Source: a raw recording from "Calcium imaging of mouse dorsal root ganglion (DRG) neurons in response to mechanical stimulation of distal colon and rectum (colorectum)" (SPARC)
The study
Colorectum, spinal nerves and DRGs (T12 to S1) are removed together and kept in warm Krebs solution. The authors apply mechanical stimuli (distension, mucosal shear), then chemicals, to the colorectum and image the attached ganglia to characterise its sensory neurons and locate them among the DRGs.

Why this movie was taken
It is one of many recordings in this survey; nobody chose it for what it shows. It films the L1 DRG of a saline-group mouse, widefield. VGLUT2 neurons express GCaMP6f (brighter when calcium rises); only a small share of a ganglion's neurons serve the colon. The file name indicates graded distension (steps from 15 to 60 mmHg); "Lyr2" probably means a second focal layer. Left: fluorescence as deposited, reduced in size. Right: aligned, lightly smoothed rise over baseline relative to surroundings (black none, white 4%); it hides field-wide changes, and focus shifts, movement or debris can light it up. Dust can appear as rings or crescents. The 175 frames are 1 in 7 of 1225, so brief events can be missed. Stimulus onsets, frame times and scale are not recorded; complete recordings in the series last about 30 to 35 s.

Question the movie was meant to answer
Do any neurons in this ganglion change their calcium signal during colorectal distension, and if so, where and when?

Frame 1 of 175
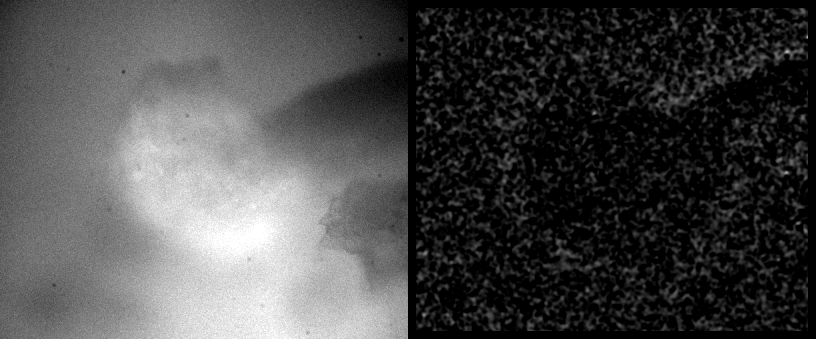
The L1 dorsal root ganglion holds the cell bodies of sensory neurons whose axons split, one branch running to peripheral tissue and the other to the spinal cord. A small minority supply the colorectum, reaching it from this level probably through the lumbar splanchnic nerves. When the gut wall stretches, mechanosensitive endings depolarise and fire; spikes travel up the axon, and those that invade the soma open voltage-gated calcium channels. GCaMP6f in the VGLUT2 neurons, which are glutamatergic, then brightens, typically rising within tens to hundreds of milliseconds and fading over a second or so after firing stops. Graded distension tests which somata respond and at what pressure, since known colonic afferents include both low- and high-threshold types.

At this moment the ganglion appears quiet. It glows as a rounded mass with faint, soma-sized mottling, which probably combines resting GCaMP6f fluorescence, autofluorescence and blur from cells at other depths. No neuron stands out above baseline: the change map shows only fine grain within the ganglion, and the weak patches along its margins do not have the compact shape of a soma. Silence here cannot identify colonic neurons, because afferents serving any target may rest silent, and we do not know whether distension has begun.

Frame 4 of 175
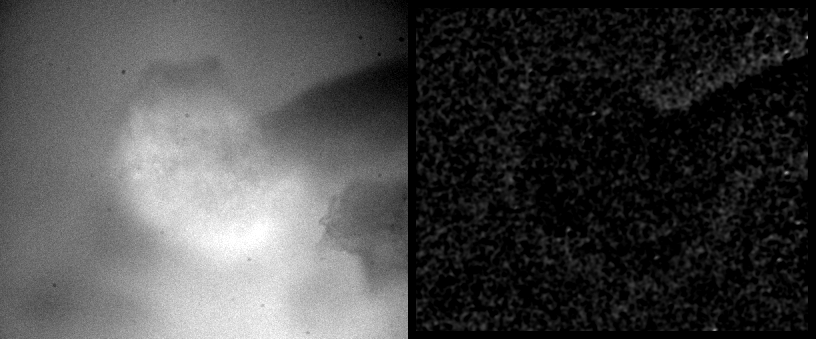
The ganglion stays quiet: none of its neurons shows a calcium rise over this interval, which is probably about half a second if this is a complete recording of the usual length. The mottled somata keep their resting fluorescence, and the change map inside the ganglion holds only flickering grain, with no compact patch that builds up and lasts as a firing soma would. The one sustained signal is a faint band outside the ganglion, following the edge of the dark structure beside it. A slight shift or focus change at that edge explains it better than neural activity.

GCaMP6f would probably have reported a strong burst in an in-focus soma within this time, although single spikes or cells at other depths could escape detection. The silence therefore fits either a gut not yet stretched or a pressure below the threshold of any colonic afferents in view, and the frames cannot separate the two.

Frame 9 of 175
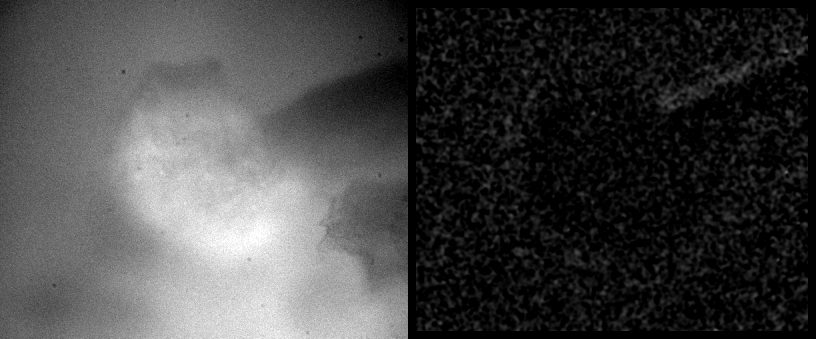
The ganglion's neurons remain quiet for roughly another second, if the recording runs the usual length, but the ganglion itself is tugged. Within about half a second, near frame 8, it jumps by roughly a tenth of a soma's width, away from the dark strip that caps it, and then stays there. So abrupt a jump, followed by a stop, could be the first pull of the distending colorectum passed along the attached nerves; a bump to the chamber would do the same, and one jump cannot tell them apart.

No soma shows a calcium rise above its surroundings that builds and lasts, so strong discharge in this focal layer is unlikely, although sparse spikes or activity in deeper, blurred somata could go unseen. The pinpoint specks fade as the tissue moves relative to fixed dust, and so are not cells. The band along the neighbouring dark structure follows an edge and weakens while the whole field dims, so bleaching or lamp settling, with the small shift, explains it better than calcium.

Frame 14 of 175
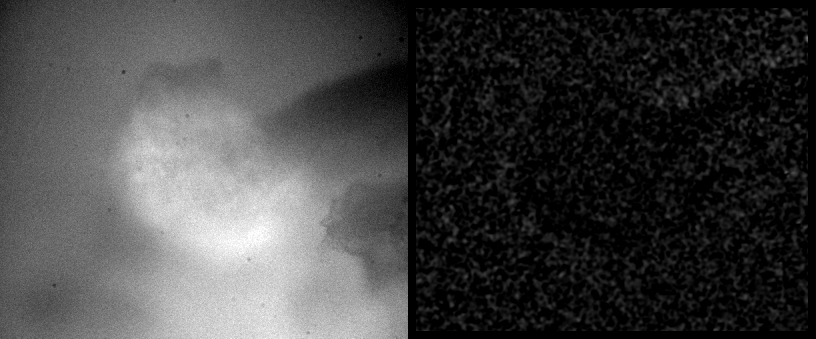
The ganglion's neurons stay at rest for about another second, assuming the usual recording length: no soma rises out of the fine grain and holds its brightness from frame to frame. About two and a half seconds have now passed without a visible transient, so neither spontaneous firing nor evoked firing strong enough to detect is evident in this focal layer. Low spontaneous firing would be unsurprising, because in other work most uninjured sensory neurons fire little without a stimulus.

The ganglion keeps the position it jumped to and does not spring back, which suits a maintained pull better than a passing knock. If that pull is the first and gentlest distension step, the silence means that no well-focused neuron answers it strongly; this remains a guess. The band along the neighbouring dark structure keeps fading without entering the ganglion, while the whole field dims with it, so bleaching or lamp settling accounts for most of its decline.

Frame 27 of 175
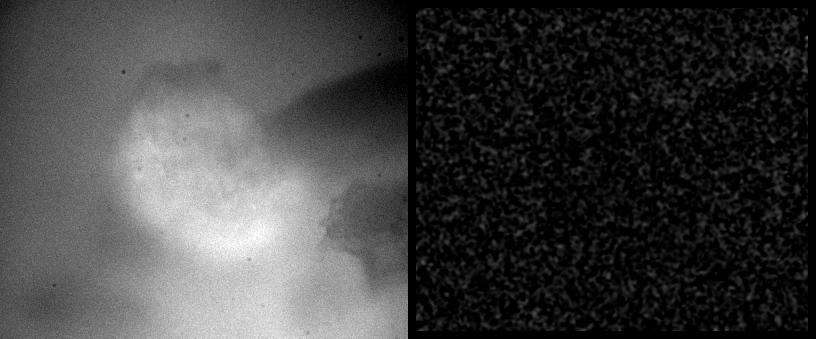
The ganglion's neurons remain at rest for roughly two to two and a half more seconds, assuming the usual recording length, bringing the quiet period to about five seconds. No soma brightens and then decays against the grain, and the mottled resting fluorescence keeps its pattern. Because GCaMP6f signals in these somata take one to two seconds to return to baseline [PMC6513768], repeated bursting in well-focused neurons would probably have shown. A neuron firing steadily from the start could still escape notice, since its raised calcium may be counted as baseline.

The ganglion is still held where it jumped earlier, now for almost four seconds. A hold of this length is what a maintained gut pressure would give if it tugs on the nerves, so the neurons may already be facing a low-pressure step that does not recruit any of them visibly. The band beside the dark structure has almost gone, in step with a slowing loss of light across the whole field, and gives no sign of neuronal activity.

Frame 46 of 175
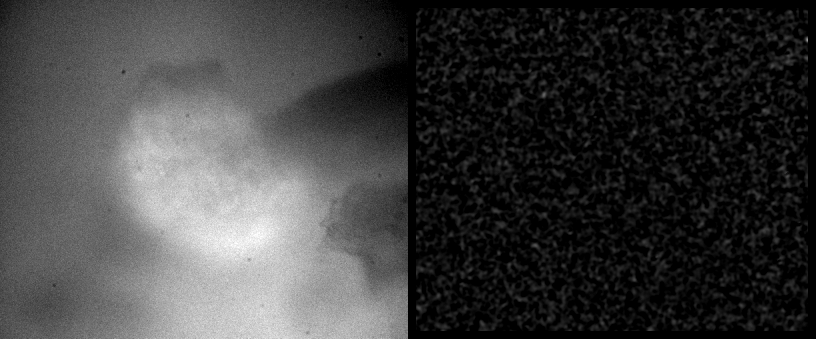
The ganglion's neurons still show no convincing calcium response through about another three and a half seconds, assuming the usual recording length, so the quiet stretch is now about eight to nine seconds. Meanwhile the ganglion is let go and pulled again: it springs back near frame 32, rests for about a second and a half, then moves away from its cap once more near frame 40 and stays displaced. The first hold lasted four to five seconds, close to the five-second pressure steps used by this kind of preparation in earlier work [PMC6513768]. Distension pulling on the nerves is therefore a good explanation, and this would be the second step. Pinpricks at fixed dust sites flare during the rest, as expected if only the tissue moves.

One weak candidate appears late. A spot at the ganglion's margin, beside the dark strip capping it, stays in place over the last few frames but barely exceeds the grain. It begins after the second pull, so it could be a neuron starting to fire or marginal tissue being dragged. A neuron would brighten further in place or decay smoothly. No neuron in focus has been strongly recruited.

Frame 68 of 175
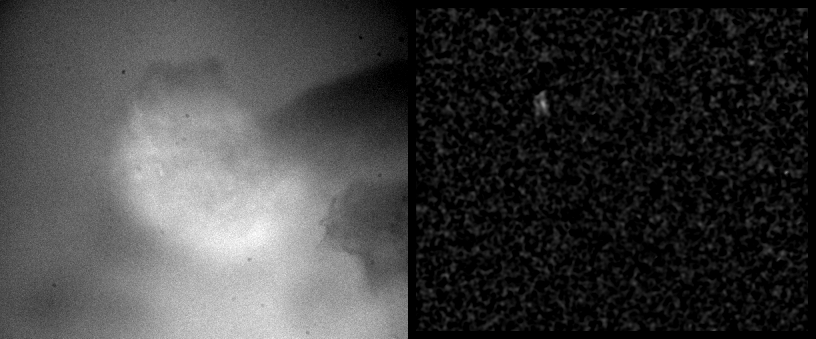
One site at the ganglion's margin, beside the dark strip capping it, now shows a sustained rise, while the other neurons in focus stay quiet. The weak candidate from the last note was a real change: over roughly four seconds, assuming the usual recording length, it builds gradually, reaches about 9% above baseline at its brightest point, and holds.

A neuron firing steadily during a maintained distension could do this, but the site does not look like a soma. Its core is a narrow strand, about one soma long and less than half a soma wide, and it slides inward along the margin by more than half a soma's width. Nor does it follow the pull. It starts several frames after the ganglion was displaced, and near frame 65, when the ganglion springs back, it neither dims nor jumps. Simple displacement of the whole ganglion therefore does not create it, while a firing afferent would be expected to fade when the gut is released. Splanchnic afferents often adapt rapidly, too [PMC6288476], which sits poorly with a slow climb. A fibre, vessel or fold of the capsule creeping or coming into focus is the likelier reading.

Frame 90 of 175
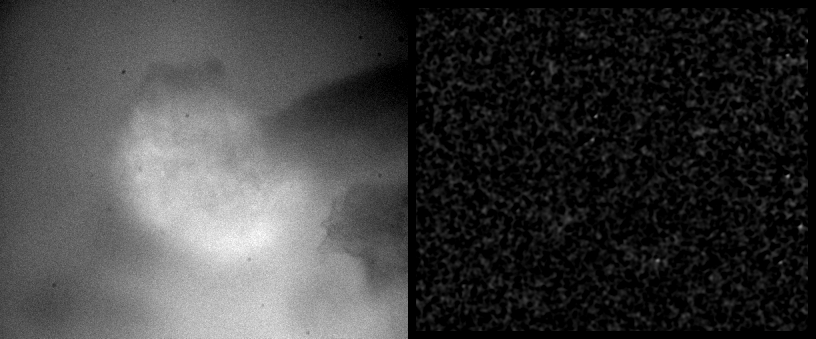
A deep neuron in the lower ganglion probably becomes active as the marginal signal dies away. A faint, round patch a little wider than a focused soma appears near frame 73, as the ganglion is pulled a third time and farther than before, and recurs in the same place through the rest of this four-second stretch. It brightens by less than 1% in this view, as blurred light from a cell below the focal plane would. In another recording of this ganglion at a different focal layer, the same place lights up as a clearer soma-sized disc, so it is unlikely to be chance grain or drifting debris. Its onset with the third pull could mean recruitment by a higher pressure, but it is too weak here, and seen at one step only, to establish that.

The marginal strand beside the cap dims over about two seconds and is almost gone by frame 80. Its decline starts just before the third pull, so the pull did not trigger it. The fade is slow enough to suit calcium clearance, but the patch was sliding inward and had no soma's shape. The ganglion's mottling stays as sharp as before, so general defocus does not explain either change.

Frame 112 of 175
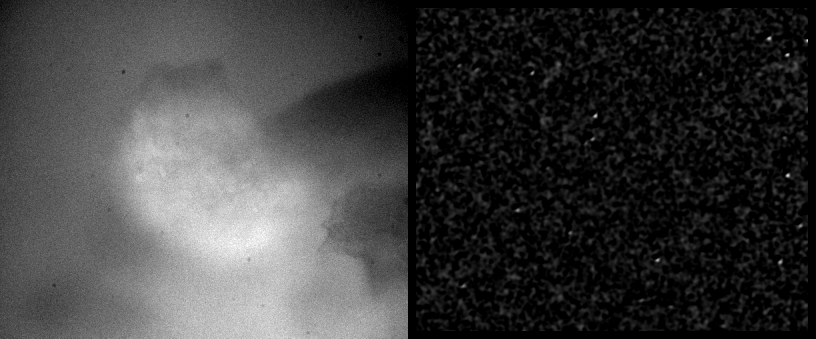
The ganglion's deep candidate neuron falls silent, and no well-focused soma replaces it. Its faint glow in the lower ganglion fades over the first second or so, around the time the ganglion springs back near frame 98, and it has not returned by the end. Silence after release would suit a stretch-driven afferent, but the signal is too weak to time precisely.

The ganglion rests for about a second and a half, then near frame 105 is pulled a fourth time, farther than in any earlier hold. The regular hold-and-release pattern, with the pull growing over the last three steps, fits graded distension better than spontaneous gut contraction.

A second patch brightens on the margin beside the cap, starting as the ganglion springs back, peaking near frame 103 and reduced to a remnant by frame 112. It is not a simple repeat, because it lies about one soma's width farther inward than the first patch. A neuron's soma stays where it is, so either two cells fired in turn or one strand of marginal tissue has slid inward. The earlier creep in the same direction favours sliding tissue.

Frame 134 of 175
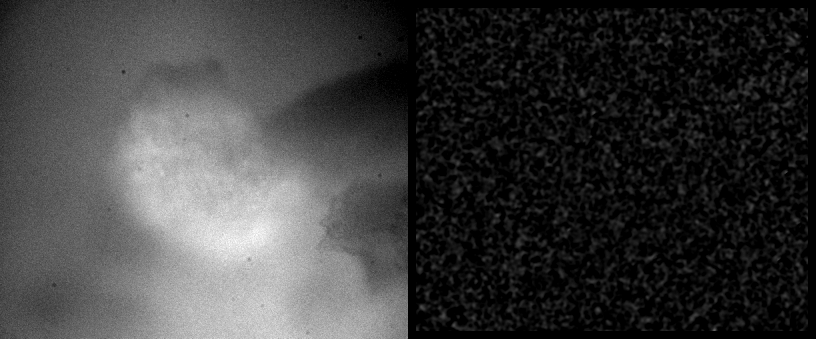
The ganglion's neurons give no visible answer to the strongest pull. For about three more seconds, assuming the usual recording length, the ganglion is held at its greatest displacement, creeping slightly farther, and no soma-sized rise builds and lasts. The deep candidate in the lower ganglion, seen during the third hold, does not clearly return. If the fourth hold is the highest pressure, a neuron recruited by stretch should have fired again, unless it adapted or this larger pull moved it farther out of view, so the case for a distension-driven neuron weakens.

The remnant of the inner marginal patch dies away within the first second or two. A faint streak at the cap's edge early on comes and goes while that edge is displaced, and probably reflects movement.

Near frame 130 the ganglion springs back within about half a second, and pinpricks at fixed dust sites, inside and outside it, vanish together because the tissue is again close to its usual place. The marginal signal does not reappear on this release, although it began on the last one. Release alone therefore does not produce it.

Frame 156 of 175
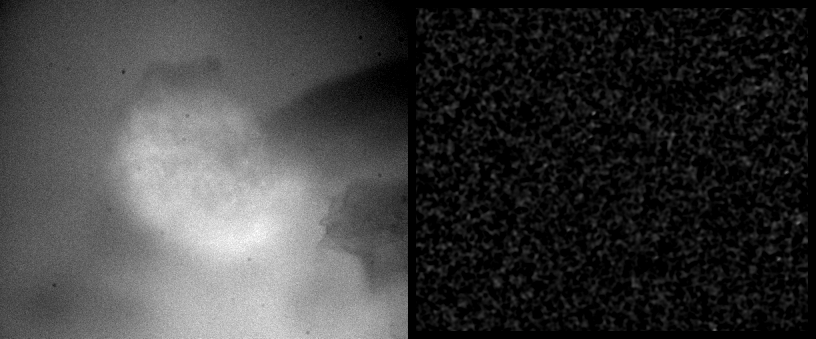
The ganglion's neurons stay quiet for about another four seconds, assuming the usual recording length: no soma fills with calcium and holds it, and neither the marginal strand nor the deep candidate returns. Stimulation is probably over. The ganglion has been let go after its fourth hold and is not pulled again; it only relaxes a little farther over the first two seconds and then sits still. With four pressure levels in such a series, a fourth and last release fits the end of the distension.

Faint pinpricks at fixed dust sites reappear as that slow relaxation shifts the tissue, while the ganglion's mottling stays as sharp as before, so focus is holding. A weak, diffuse band along the neighbouring dark structure follows an edge rather than a cell.

The ganglion now rests at almost the same position it took between the earlier pulls, where the marginal patches were bright, yet they are absent. Position alone does not make them. Something at the margin changed locally, either calcium in a cell or fibre, or the tissue itself.

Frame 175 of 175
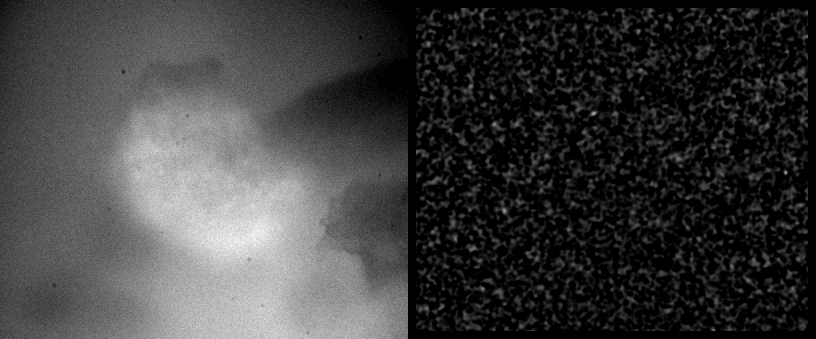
The ganglion's neurons stay quiet to the end, roughly another three to four seconds assuming the usual recording length, and the ganglion itself stays still and in focus. The whole field dims slightly partway through, outside the ganglion too, and the grain brightens everywhere in the last frame; neither is neurons acting together, and smoothing over fewer frames probably causes the latter.

Over the whole recording, no distension response is established, although the stimulus has probably left its own record. The ganglion was displaced four times, for about five seconds each with short releases between, near frames 8 to 32, 40 to 65, 73 to 98 and 105 to 130, as stepped distension pulling on the nerves would do. No well-focused soma brightens repeatedly with these holds. A sustained rise of about 2% or more in every hold should have shown; brief spikes or a response to one step could be missed. Two candidates remain. The marginal strand, from about 9 to 16 seconds and again, farther inward, near 20 to 23, ignores the holds and slides, so it is probably not a soma. The faint deep neuron is active during the third hold only. A pressure trace and refocusing on that cell would settle its role.

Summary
The L1 ganglion houses sensory cell bodies, a few of which serve the colorectum. Stretch excites mechanosensitive endings in the gut wall. Spikes that reach the soma open calcium channels, and GCaMP6f in VGLUT2 neurons brightens. Times below assume about 0.2 s per frame, or about 35 s in all.

The ganglion is displaced four times, near frames 8 to 32, 40 to 65, 73 to 98 and 105 to 130, by about a tenth to a quarter of a soma's width and increasingly over the last three. Each hold lasts about five seconds with a short release between. Earlier work with this kind of preparation used four five-second steps of 15, 30, 45 and 60 mmHg [PMC6513768], so these holds probably mark the distension, pulling through the nerves. No well-focused soma brightens with them repeatedly. A narrow strand at the margin, beside the dark cap, brightens from about 9 to 16 s, slides inward, and is followed near 20 to 23 s by a weaker patch one soma's width deeper. A faint, round, out-of-focus patch in the lower ganglion is active from about frame 73 to the mid-90s. After the fourth release nothing responds.

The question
The movie answers only partly. One neuron probably changes its calcium: a deep cell in the lower ganglion, faintly brighter (under 1%) during the third hold, for example in frames 74 and 90. The same place shows a clearer soma-sized signal in another recording of this ganglion at a different layer, but there its activity does not keep to the holds, and here it fails to return during the stronger fourth pull. I cannot therefore call it a distension response. The brighter marginal site (clear at frame 68, almost gone by frame 80, with an inner patch near frame 103) is less likely to be a neuron: it is thinner than a soma, it moves, and it neither follows the holds nor ends with them. No other soma in focus responds, as frames 14, 125 and 175 illustrate. A neuron rising by about 2% in every hold should have been seen. Brief spikes, single-step responses, cells out of focus and cells firing steadily from the start are not excluded.

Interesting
1. The movement of the ganglion may serve as the missing stimulus record. Another distension recording of this ganglion shows displacements at almost the same frames, which spontaneous contractions would hardly reproduce. Confidence that they mark pressure steps: fairly high; their link to exact pressures is inferred. Recording pressure with ganglion position, then repeating the steps with the nerve slackened, would test it.

2. The deep neuron is active in two recordings but at different points in the sequence. It could be a slowly cycling, spontaneously active cell that serves any target, or a colonic afferent with variable responses. Confidence that it is a neuron: moderate; that it serves the colon: low. Refocusing on it, recording without distension, and tracing from the colon wall would tell.

3. Silence in focus during the strongest pull is plausible at this level. Muscular afferents are rare in the splanchnic pathway, and the common mesenteric type often adapts rapidly, with thresholds in the noxious range [PMC6288476]. L1 colonic cells might fire only briefly at each pressure onset, and keeping one frame in seven can miss that. Examining every frame around the onsets would check it, with a depolarising potassium pulse to count viable neurons.

